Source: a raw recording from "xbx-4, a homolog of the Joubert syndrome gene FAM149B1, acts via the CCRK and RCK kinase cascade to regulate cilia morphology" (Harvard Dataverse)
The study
The authors film GFP-tagged XBX-4 in sensory cilia of live C. elegans, in wild type and in mutants of dyf-18 (the worm CCRK kinase), and make kymographs to measure particle velocities where possible. The reporters cover AWA, amphid and phasmid cilia.

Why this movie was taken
It is one of the wild-type AWA recordings. All deposited recordings are included, also those filed as not moving or discarded, so particle movement should not be assumed. It shows a live head; AWA is an olfactory neuron. Grey is XBX-4::GFP, from a gpa-4-derived AWA promoter (promoter and tag order inferred from the file name); dendrites and autofluorescence may also appear. No structure is labelled. Single plane, one channel (488 nm), 512 x 512 px, 0.133 µm per pixel (about 68 µm across). 135 frames, 0.262 s apart, 0 to 35.2 s; each averages 3 raw frames. No stimulus is recorded; age, immobilisation and orientation are unknown. Smoothed, fixed contrast, gamma 0.5 (bright spots may clip), no bleach correction. Probably motion-aligned before deposit: black edges, whole-image jumps or rotations may be artefacts.

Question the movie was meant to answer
Where is XBX-4::GFP in wild-type AWA cilia, and does any of the signal move along them?

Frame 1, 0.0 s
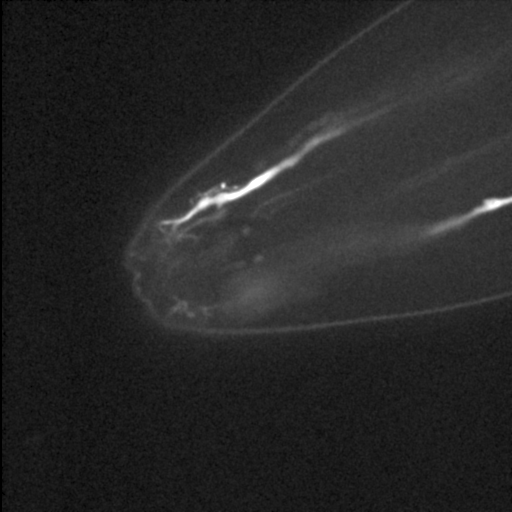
AWA is one of a left-right pair of olfactory neurons. Its dendrite runs to the nose, where it carries a sensory cilium that, as other work shows, fans into fine microtubule-supported branches, a large membrane area for odorant receptors such as ODR-10. No protein synthesis occurs inside cilia, so in general kinesin-2 motors carry intraflagellar transport (IFT) trains outward and dynein returns them. CCRK-family kinases such as DYF-18 help regulate this traffic. The experiment asks whether XBX-4, the FAM149B1 homolog, enters AWA cilia, and whether it rides such trains or is simply resident or diffusing.

In this wild-type head, XBX-4::GFP is concentrated in a continuous process that brightens toward the nose, narrows, and gives off thin side filaments, fitting an AWA cilium and the dendrite behind it. No transition zone is marked, so I cannot place the ciliary base. A second strong process, probably the contralateral AWA, is sharp only further back, where it carries a swelling, and blurs forward as it leaves the focal plane; dimmer branched signal on that side of the nose may be its endings. The faint body outline is probably cuticle autofluorescence. The reporter thus fills stretches of neurite more than discrete puncta, and one frame cannot show transport.

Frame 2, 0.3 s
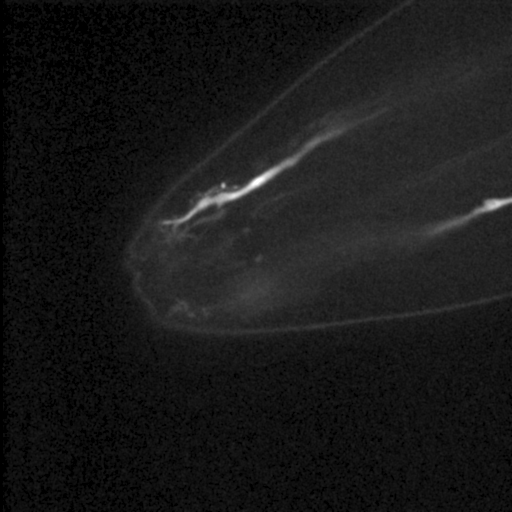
XBX-4::GFP does not visibly redistribute in the AWA endings over this quarter second. The neurite, its side filaments and the small bright punctum beside it keep their positions and shapes. Everything dims together, including the cuticle and the empty field outside the worm, so the fall mostly reflects weaker excitation or detection, perhaps with some bleaching, rather than the protein leaving the cilium.

With less clipping, XBX-4 shows a clearer peak in the thickened stretch behind the fine branches. This could be an enrichment near the ciliary base, or simply more cytoplasm or membrane in focus there.

In other C. elegans cilia, IFT trains travel at roughly 0.5 to 1.3 µm/s, so one would advance only about 1 to 3 camera pixels in this interval. The isolated punctum shows no such step, but trains inside the bright neurite could easily be hidden by the surrounding signal, so transport remains untested.

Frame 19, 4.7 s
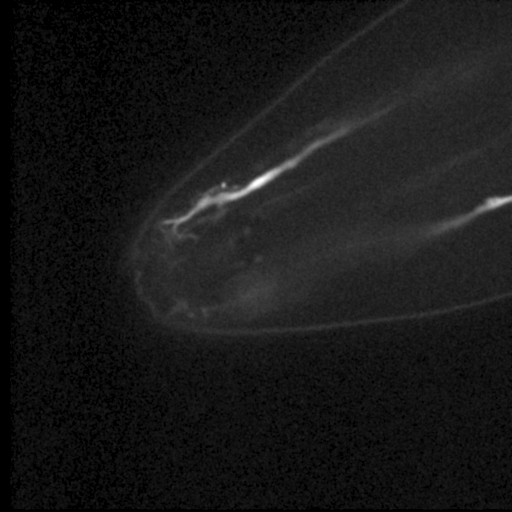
Most XBX-4::GFP in AWA keeps its place over these 4.4 s, which points to a standing pool rather than bulk movement. The peak in the thickened stretch, the small punctum beside the neurite and the swelling on the probable contralateral dendrite all hold position. An IFT train at the usual speeds would have covered about 2 to 6 µm, so the punctum is not a continuously running train; it could be a paused particle, a filament seen end-on or local membrane. Faint trains, or diffusing XBX-4, could still be hidden within the neurite.

What changes is the distal part of the cilium. The neurite beside the punctum loses about a quarter of its signal while the thickened stretch loses none, which bleaching of the whole cell would not do. A curved side branch near the tip becomes clearer, while a filament alongside the neurite fades. The nose cuticle also lies somewhat under 1 µm closer to the cilium tip. Together these suggest slight tissue movement or focal drift, perhaps from head muscle or pharynx, bringing different parts of the cilium into focus, rather than XBX-4 moving between branches or branches growing.

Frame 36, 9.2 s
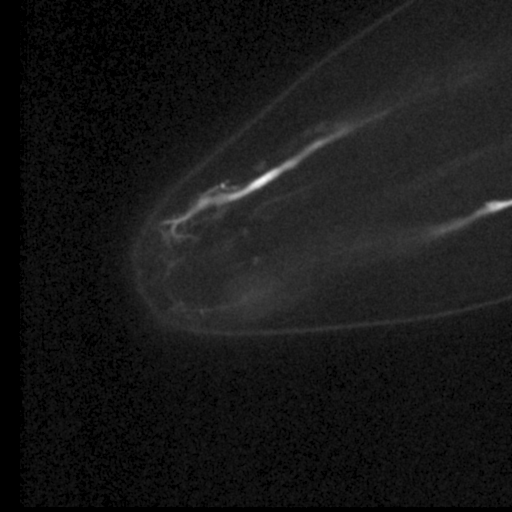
XBX-4::GFP still sits as a standing pool in AWA: the peak in the thickened stretch and the swelling on the probable contralateral dendrite hold their places relative to the head. No discrete particle stands out along either process, though trains masked by the bright neurite remain possible.

The distal cilium is what changes. The neurite between the thickened stretch and the tip loses over a third of its signal beside the punctum, mostly between about 7 and 9 s, and blurs toward the tip, while the thickened stretch stays as bright as before. The curved branches at the tip resolve into a sharper fork. The small punctum dims and now looks continuous with a curled filament, which favours a bend or end-on branch over a paused particle. On the other side of the nose, spotty signal gives way to a thin line leading back to the blurred patch, strengthening the case for contralateral AWA endings.

These changes on both sides, with softer nose cuticle, are best explained by the head tilting or shifting through focus. Branch growth or XBX-4 leaving the cilium would be less likely to change both sides together, and no matching gain appears in the thickened stretch.

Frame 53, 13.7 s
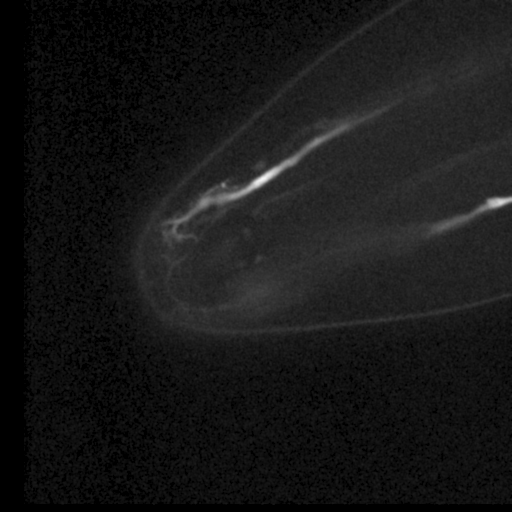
XBX-4::GFP remains a standing pool in AWA: over 4.5 s, enough for a typical IFT train to cover roughly 2 to 6 µm, the peak in the thickened stretch and the contralateral swelling stay in place. The small punctum also stays at the bend of its curled filament, and no particle can be followed along either process.

The clearest gain is anatomical. A forked filament near the midline of the nose now joins a thin arc that curves back toward the blurred contralateral patch, so it is probably a distal branch of the other AWA. The arc comes and goes over these seconds while the nose outline shifts slightly, which fits branches passing through focus better than growth or a wave of XBX-4.

XBX-4 therefore seems to reach fine endings on both sides. I earlier called these endings "membrane", but the reporter cannot separate membrane-associated, axonemal and soluble XBX-4.

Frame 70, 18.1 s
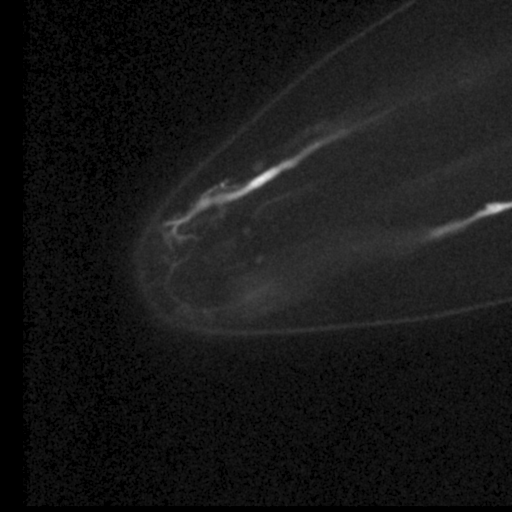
XBX-4::GFP again shows no net transport in AWA over these 4.4 s. The peak in the thickened stretch stays put, and no particle can be followed along either neurite, though trains too faint to stand out against it are still not excluded. The swelling on the probable contralateral dendrite does shift by somewhat under 1 µm, but the neighbouring body-wall cuticle shifts the same way while the nose barely moves. The dendrite is therefore being carried by a slight pivot of the head, or by imperfect motion correction, rather than moving cargo.

The near AWA dendrite also fades behind the thickened stretch, while the contralateral one stays sharp. This fits a slight tilt taking that segment out of focus better than XBX-4 draining from it, since no signal visibly builds up next to it.

The former punctum now looks more like part of a small tuft of fine filaments, further supporting a bent or end-on branch over a paused IFT particle.

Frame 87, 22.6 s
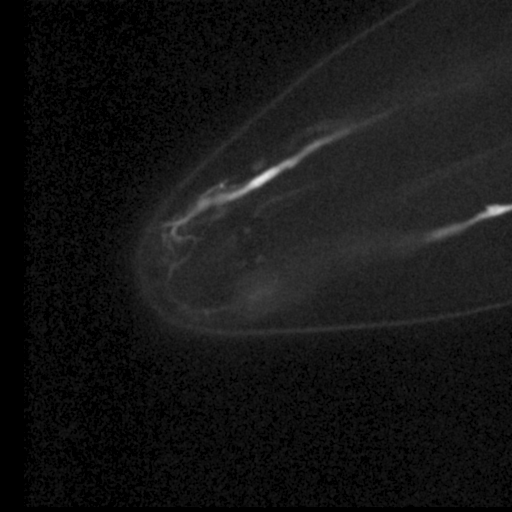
XBX-4::GFP stays a standing pool in AWA, with no directed movement visible. Over another 4.5 s the peak in the thickened stretch keeps its place and shape, and no particle separates from either neurite. A stable enrichment does not mean the molecules are fixed: XBX-4 could exchange by diffusion, or ride faint trains, without changing this steady profile. The contralateral swelling shifts by only about 0.4 µm, and the cuticle beside it moves the same way, so the slight head pivot or residual alignment error continues.

The fine tuft beside the neurite again looks more like a compact dot, in the same place. That reversal supports a bent filament passing through focus rather than arriving or departing cargo.

Fine branches from the near AWA tip now appear to reach almost to the midline fork. My assignment of that fork to the other AWA is therefore less secure: endings from both sides may overlap there, and this single plane cannot show which cell owns it.

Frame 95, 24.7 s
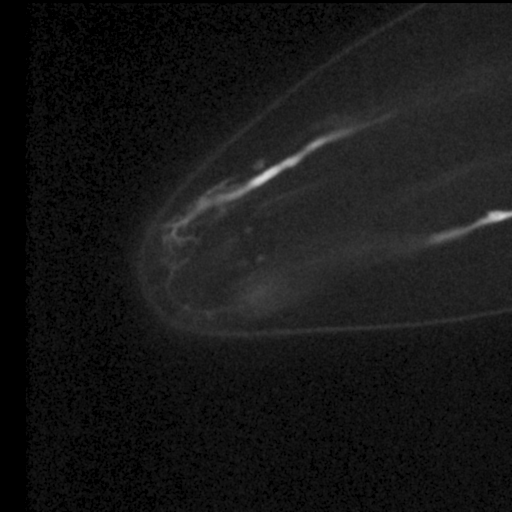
XBX-4::GFP brightness shifts back along the near AWA while the head behind it swings. In 2.1 s the neurite beside the tuft dims by about 30% and the tip blurs, the dendrite just behind the thickened stretch brightens by nearly half, and the peak itself settles almost 1 µm further from the nose. Retrograde flow of XBX-4 could do this, but focus is likelier: the change spans the whole visible process at once, the compact dot opens again into fine filaments, and no particle can be followed along either neurite.

The contralateral swelling drifts steadily by about 0.7 µm, but mostly across its dendrite rather than along it, and the neighbouring body-wall cuticle shifts by about the same amount. Motor-driven cargo would follow the dendrite's microtubules, so this is the continuing pivot of the whole head, from weak muscle activity or imperfect alignment. The same pivot probably carries the distal cilium out of the focal plane and the dendrite into it.

Small bright spots stand out along the thin arc on the other side. They could be branch points, bends or local XBX-4 enrichments, but none can be traced moving along it.

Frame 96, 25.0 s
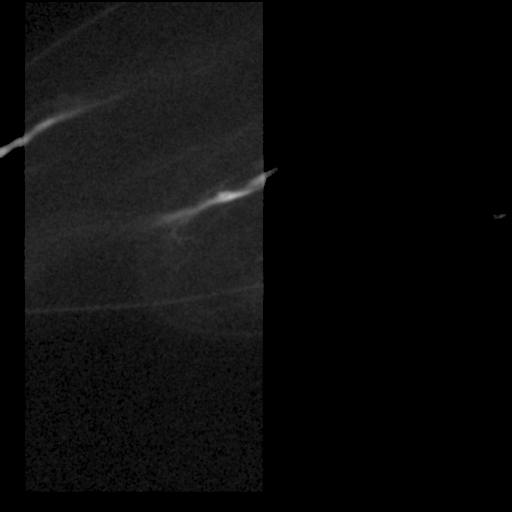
The worm probably did not move here, and XBX-4::GFP did not jump between neurites. The head appears displaced by about 36 µm within 0.26 s, but faint copies of the forked ending, the nose outline and the contralateral swelling remain at their former places. A head cannot occupy two positions, so the averaged image most likely combines correctly and wrongly aligned raw frames.

Both AWA dendrites and the body-wall cuticle shift together without bending, unlike a muscle-driven head swing. The contralateral dendrite now lies almost where the near AWA neurite was, so the alignment probably locked onto the wrong neurite. The extra brightness beyond its swelling is then best read as overlap with the near neurite, not XBX-4 accumulating.

The swelling keeps its form and its spacing from the other dendrite, so nothing indicates redistribution. The cilia are largely lost from view, so this interval cannot test transport and would put a false step in a kymograph.

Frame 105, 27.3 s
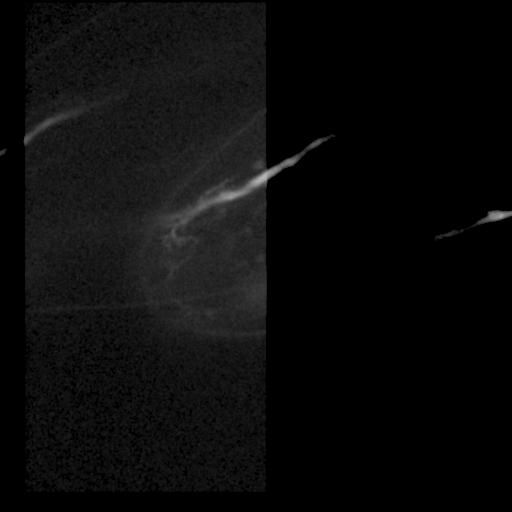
The near AWA's endings reappear because correctly aligned exposures again dominate the average, not because XBX-4::GFP re-enters the cilium. The forked tip, the fine tuft beside the neurite and the nose outline strengthen together by 25.7 s, weaken at 26.8 s and return by 27.3 s, while the displaced head does the opposite. Neither copy slides toward the other. A real head swing would pass through intermediate positions, so this supports the alignment error proposed earlier.

The swelling on the probable contralateral dendrite comes back within a fraction of a micrometre of its former place, and the fork keeps its shape, again fitting a standing pool. A bright spot beside the tuft, some 7 µm nearer the tip than the thickened stretch, is strongest when the displaced head dominates and weakest when the true endings do. It is the displaced swelling lying over the near neurite, so its flicker does not report XBX-4 gathering or leaving.

Typical IFT trains would travel about 1 to 3 µm in 2.3 s. I can follow none, but with two superimposed heads their absence says little about XBX-4 transport.

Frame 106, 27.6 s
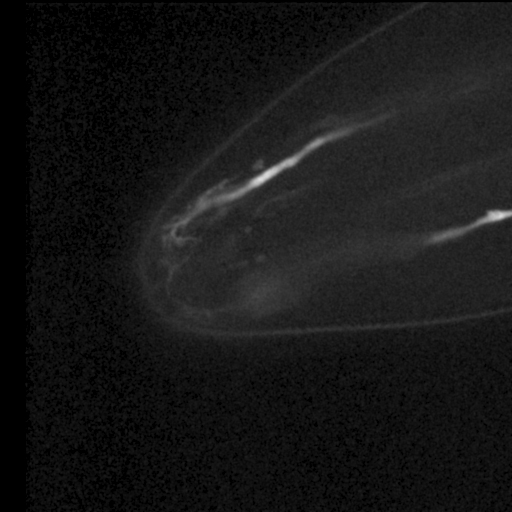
XBX-4::GFP appears undisturbed in AWA after the apparent head jump, which fits the alignment-error explanation. The displaced head is gone, and the whole nose and both processes show together again. The fork, the small tuft and the contralateral swelling match the positions of their correctly aligned copies 0.26 s earlier. The second bright patch nearer the tip disappears along with the displaced swelling, so it was overlap. XBX-4 has a single clear peak again in the thickened stretch, still consistent with a standing pool.

The contralateral process can now be followed as haze running forward from its sharp segment to the blurred patch near the nose. That supports one continuous neuron passing out of focus, rather than XBX-4 stopping along its dendrite. The fainter lines between the processes are unidentified, perhaps pharyngeal lining.

A typical IFT train would advance only about 1 to 3 camera pixels here, so transport remains untested over this step.

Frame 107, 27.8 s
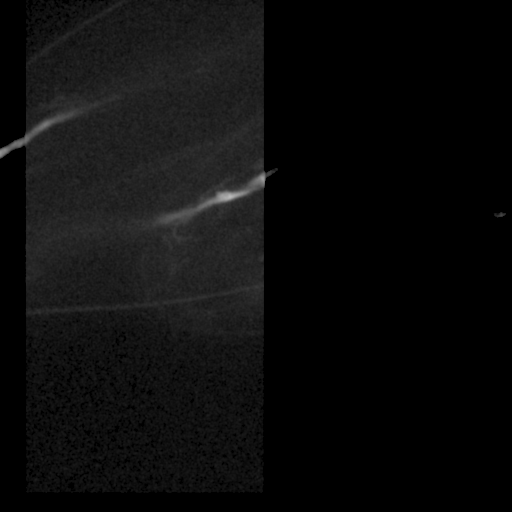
XBX-4::GFP and both AWA neurons probably stayed where they were, and the alignment error seen at 25.0 s has returned. The body-wall cuticle, the near dendrite and the contralateral swelling shift together by about 36 µm in 0.26 s without bending. That is over 100 times faster than typical IFT. Muscle could not hold the head in two places either, yet faint traces of the midline fork and nose outline persist where they were.

Even the isolated fragments fit this reading. One lies at the contralateral swelling's former position, and another continues from the near AWA's former thickened stretch, so they are probably remnants of correctly aligned exposures rather than detached XBX-4 particles. The bright patch beyond the displaced swelling overlaps that same stretch and does not show accumulation.

The recurrence of nearly the same offset favours registration repeatedly matching the wrong neurite. Most of the near cilium is lost from view, so this interval says nothing about transport.

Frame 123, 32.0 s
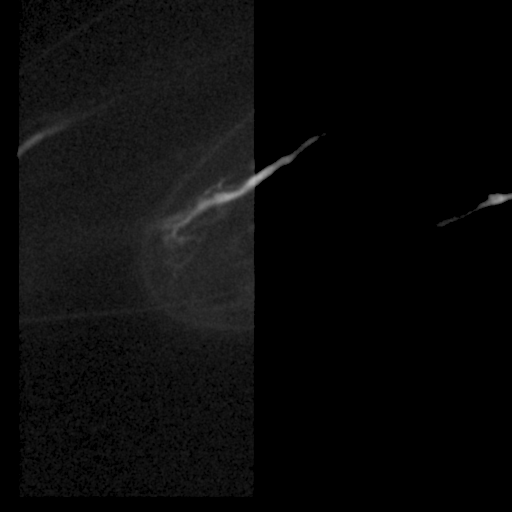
XBX-4::GFP still shows no directed movement in either AWA neuron, and the endings return at 32.0 s because correctly aligned exposures are averaged in again. From about 29.1 to 31.7 s, only the displaced head is visible, with no ghost of the nose. That gives about 2.6 s of undoubled dendrite, in which the contralateral swelling stays within about 1 µm of its place and no particle can be followed. Since the near cilium lies outside this view, that says little about IFT.

The swelling and the process ahead of it soften and dim, then partly recover by 31.7 s, while the near dendrite brightens, the reverse of the contrast at 18.1 s. A head tilting back and forth through focus explains this better than XBX-4 draining from one neuron and refilling.

The fork and tuft return in the same arrangement, whereas the swelling lies roughly 2 µm from its earlier correctly aligned position, mainly across its dendrite. This again suggests head pivot or residual misalignment, although the cuticle beside it is now hidden. Faint displaced copies persist, so brightness along the near neurite remains unreliable.

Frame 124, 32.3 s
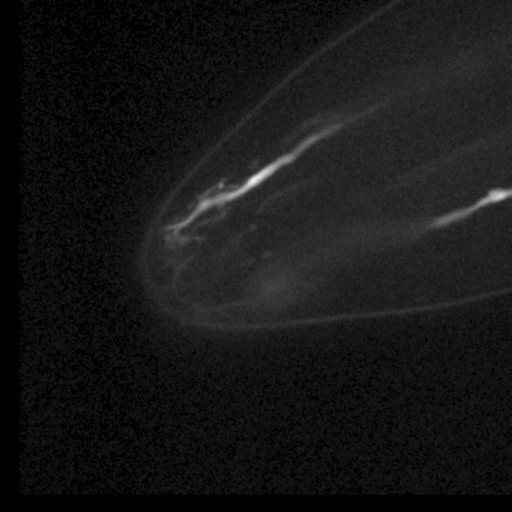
XBX-4::GFP is revealed again along the whole near AWA ending as the head returns to correct alignment. The isolated neurite fragments seen 0.26 s earlier now fall within two continuous processes, the near dendrite behind its thickened stretch and the contralateral dendrite with its swelling. That confirms they were remnants of aligned exposures, not detached cargo. The fork and tuft lie where they did at 32.0 s.

The profile differs from the last whole-head view at 27.6 s: the neurite beside the tuft is about twice as bright, the compact dot is back, the dendrite behind the thickened stretch is a third dimmer, and the peak lies almost 2 µm nearer the tip. The tip is also sharper, so the distal cilium has probably tilted back into focus, reversing the fading seen up to 24.7 s, although forward movement of XBX-4 during the unusable interval cannot be excluded.

The curved branch at the near AWA tip stops short of the midline filament, which curves along the nose edge and leads back to the blurred contralateral patch. This strengthens the assignment of that arc to the other AWA, although a single plane cannot prove continuity. A typical IFT train would move only about 1 to 3 camera pixels here, so this step cannot test transport.

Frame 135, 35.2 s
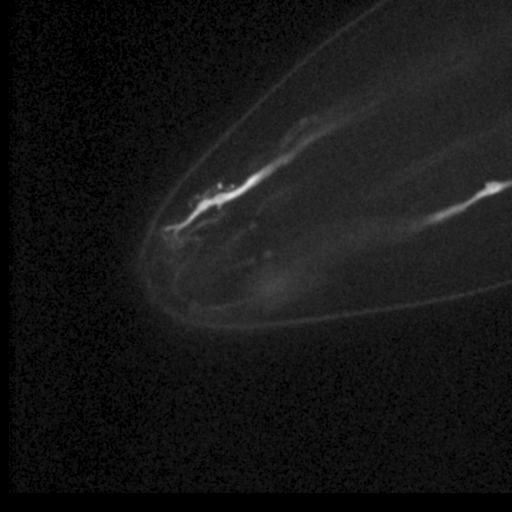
XBX-4::GFP brightness moves sharply toward the tip of the near AWA, but most of the change comes too fast for transport. The thickened stretch loses nearly half its signal while the neurite beside the tuft about doubles and becomes the brightest part of the cell. Most of this happens by 32.8 s, within about half a second, when an IFT train would cover well under 1 µm, whereas the two stretches lie about 6 µm apart. The tip sharpens, the dendrite behind dims, a loop beside it comes into view and the contralateral dendrite brightens, all as expected if the head tilts through focus.

The stable peak in the thickened stretch therefore partly reflected focus, weakening the case for enrichment near the ciliary base. The tuft beside the near neurite resolves into several small beads that then hold position, although typical IFT trains would cover about 1.5 to 4 µm in these 2.9 s. They could be bends, end-on branches or local enrichments.

The contralateral swelling shifts about 1.2 µm almost entirely across its dendrite, with the cuticle on both sides while the nose stays, so the head pivots, or alignment is imperfect. XBX-4 appears to reach AWA's fine endings; its transport remains unresolved.

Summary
AWA is a paired olfactory neuron whose dendrite ends in a branched sensory cilium at the nose. Proteins made elsewhere in the cell enter the cilium by diffusion or on kinesin-2-driven IFT trains. In this wild-type head, XBX-4::GFP fills a near AWA dendrite, a thickened stretch and fine endings, and a probable contralateral dendrite with a swelling. From 0.3 to 24.7 s no particle travels along it, but the neurite ahead of the thickened stretch fades by about 70% while the thickened stretch barely dims, and its tip blurs. Between 25.0 and 32.0 s repeated jumps of about 36 µm, with ghost copies, are most likely alignment errors. After 32.3 s the pattern reverses: the distal neurite regains its early brightness and the thickened stretch halves, mostly within half a second. That is too fast for IFT over about 6 µm and favours a head tilting through focus over bleaching or XBX-4 redistribution.

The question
The movie answers this partly. XBX-4::GFP lies in AWA dendrites and probably throughout the ciliary endings, including fine branches (0.0, 13.7, 24.7 and 35.2 s). Without a transition-zone marker, the ciliary base and any enrichment there cannot be fixed, and GFP cannot separate axonemal, membrane-associated and soluble protein. From 0.3 to 24.7 s no track at 0.3 to 1.2 µm/s rises above chance in the near distal neurite or the contralateral dendrite. A compact particle adding about 10% to the local signal would have shown; one adding 5% could be missed. This does not show that XBX-4 is immobile: fainter trains could hide in the bright neurite, and a diffusing pool would look equally steady. Drift of the swelling followed the cuticle, so it was not transport. Most frames from 25.0 to 32.0 s, such as 27.8 s, are unusable for kymographs.

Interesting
1. XBX-4 extends far behind the cilium, with a persistent swelling nearly 50 µm from the nose (0.0 and 35.2 s). It could be a dendritic varicosity, a stalled organelle or overexpression spillover. In another wild-type recording of the set the dendrites are only a faint haze, so it may not be typical. I am confident of the dendritic signal, not its cause. Endogenous tagging and co-imaging with membrane, mitochondrial and transition-zone markers would test this.

2. Endings from the two sides come close at the nose midline (13.7 and 24.7 s). Electron microscopy shows each AWA cilium spreading from its lateral lip into the neighbouring dorsal and ventral lips (PMC3965213), so the two may approach each other, or may only overlap in projection. I am moderately sure of the proximity and unsure which cell owns the fork. Z-stacks with mosaic labelling of one AWA would decide.

3. The tuft beside the near neurite shows stationary beads at 35.2 s, resembling those at 0.0 s. They could be bends, end-on branches or local XBX-4 enrichments, possibly stalled trains. I favour geometry, with low to moderate confidence. Two-colour imaging with a membrane marker and an IFT protein, plus FRAP, would show whether XBX-4 is enriched there and exchanges.

